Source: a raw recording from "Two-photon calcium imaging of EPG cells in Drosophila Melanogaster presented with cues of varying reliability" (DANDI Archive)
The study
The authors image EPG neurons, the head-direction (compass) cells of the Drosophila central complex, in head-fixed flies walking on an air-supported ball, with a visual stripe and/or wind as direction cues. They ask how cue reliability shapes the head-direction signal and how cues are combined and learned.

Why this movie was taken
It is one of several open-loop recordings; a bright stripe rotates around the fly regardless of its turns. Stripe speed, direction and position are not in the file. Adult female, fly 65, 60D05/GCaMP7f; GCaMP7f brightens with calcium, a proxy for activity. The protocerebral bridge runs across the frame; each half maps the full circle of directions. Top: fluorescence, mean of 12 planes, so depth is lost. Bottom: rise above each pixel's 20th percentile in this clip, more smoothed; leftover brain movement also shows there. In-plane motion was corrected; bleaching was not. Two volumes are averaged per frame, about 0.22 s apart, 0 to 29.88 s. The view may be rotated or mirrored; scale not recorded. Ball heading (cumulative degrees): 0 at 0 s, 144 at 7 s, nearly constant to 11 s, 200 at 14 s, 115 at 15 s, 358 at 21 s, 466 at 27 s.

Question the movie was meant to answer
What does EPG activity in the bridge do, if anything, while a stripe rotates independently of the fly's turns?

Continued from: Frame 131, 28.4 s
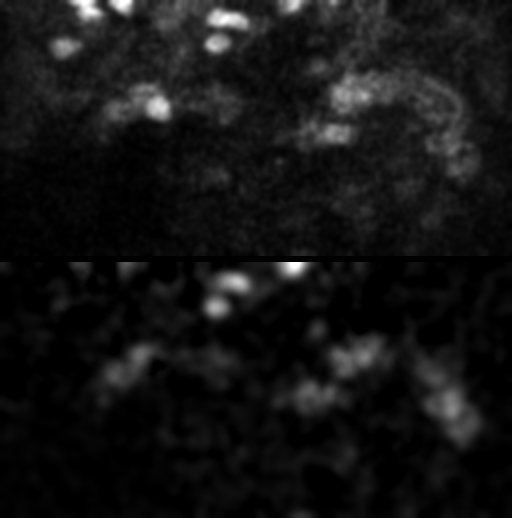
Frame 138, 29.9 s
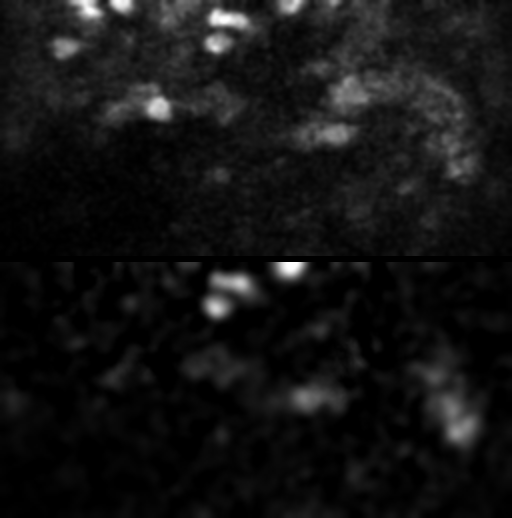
The EPG population keeps its activity at the outer end of the clear half, and the inner-arch competitor seen at 28.4 s does not win. GCaMP7f in the outer bend and just above the tip stays raised throughout, while the inner arch and crown dip at 28.8 s, return from 29.0 to 29.4 s, when the rise runs along the whole arch, and are gone by 29.9 s. The faint half does not share that first dip, so it may not be a change in the whole bump; the swings are within what GCaMP7f kinetics allow. The innermost glomeruli tend to change the opposite way.

By the last frame the peak has returned to the tip, with the innermost glomeruli raised again. In the faint half, the patch on the outer side of the bright body has nearly gone and the weak band inward of it is what remains, the expected partner. This fits one bump straddling the map's ends, but a single frame cannot establish a backward shift.

Overall, the EPG bump stays localized for much of the movie but repeatedly weakens and relocates, without the steady circling expected of simple stripe-following. Several shifts match turning; others happen while the fly is nearly still. Without stripe position, a weaker or intermittent pull by the stripe cannot be tested.

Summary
EPG neurons hold the fly's heading as a localized bump of activity. From other work, recurrent excitation sustains it, broad inhibition suppresses rivals, and self-motion and visual inputs move it. The bridge carries two copies of this map, so one rotation moves activity inward in one half and outward in the other (PMC9477501).

In the clear half, the inner-arch bump collapsed by 0.9 s, re-formed innermost by 1.7 s, and moved outward from 4 to 8.5 s, spanning most of the arch at 8.1 s. It held at the outer end to about 10 s, came back through the crown to the inner arch by 11 to 12 s, and broadened toward the crown at 14.8 s. It then moved inward, weakened and divided near 19.6 s, and re-formed at the outer end by 20.7 s. It left that end from 22.0 s, reached the inner arch by 22.7 s and the innermost glomeruli by 26 s, then probably wrapped to the outer end, where it remained at 29.9 s. The faint half often showed the expected complement, and several probable EPG somata brightened and dimmed with bump position. Brain movement is clearly suspected only in the first frame.

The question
Partly. EPG activity stays organized as a bump that moves, pauses, reverses, weakens and re-forms while the stripe rotates independently. Several shifts match turning: inward during heading gains (12 to 14, 16 to 21 and 24 to 27 s) and outward with the turn back between 14 and 15 s, as in the 14.8 s frame. Others do not. The bump moved out and back by roughly 100° between 7 and 11 s, and jumped about 150° near 22.3 s, while recorded heading was nearly constant; and it kept creeping outward from 5 to 7 s against a heading gain. Second by second, bump movement and turning are only weakly related. Simple stripe-following is not seen either: in another fly of this dataset the bump circled steadily, about once every 1.9 s, even while that fly stood still, and nothing like that occurs here. Both inputs may act, with internal drift, but without stripe position their shares, and any intermittent pull by the stripe, cannot be measured.

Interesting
1. The bump can relocate while the fly is nearly still. From 22.0 to 22.7 s, activity passes from outer glomeruli to the inner arch without peaking at the crown, and heading changes by only about 2°. This could be competition between headings favoured by different inputs. Confidence: moderate for the jump, low for the cause. Test: faster volumetric imaging with a calcium-independent marker, aligned to stripe position.

2. The bump often weakens while relocating (19.6, 22.0 and 25.0 s), with the trailing side clearing before the leading side recovers. Cue conflict or inhibition preceding excitation could explain it. Confidence: moderate for the dips, low for the cause. Test: compare amplitude at matched bump speeds in closed loop, open loop and darkness.

3. The outer tip lights up while the innermost glomeruli are still active (near 20 and 26.8 s), suggesting continuity across the map's ends. Confidence: moderate; a probable soma overlaps the innermost signal. Test: image the ellipsoid body simultaneously, where one continuous bump should cross the matching wedges.

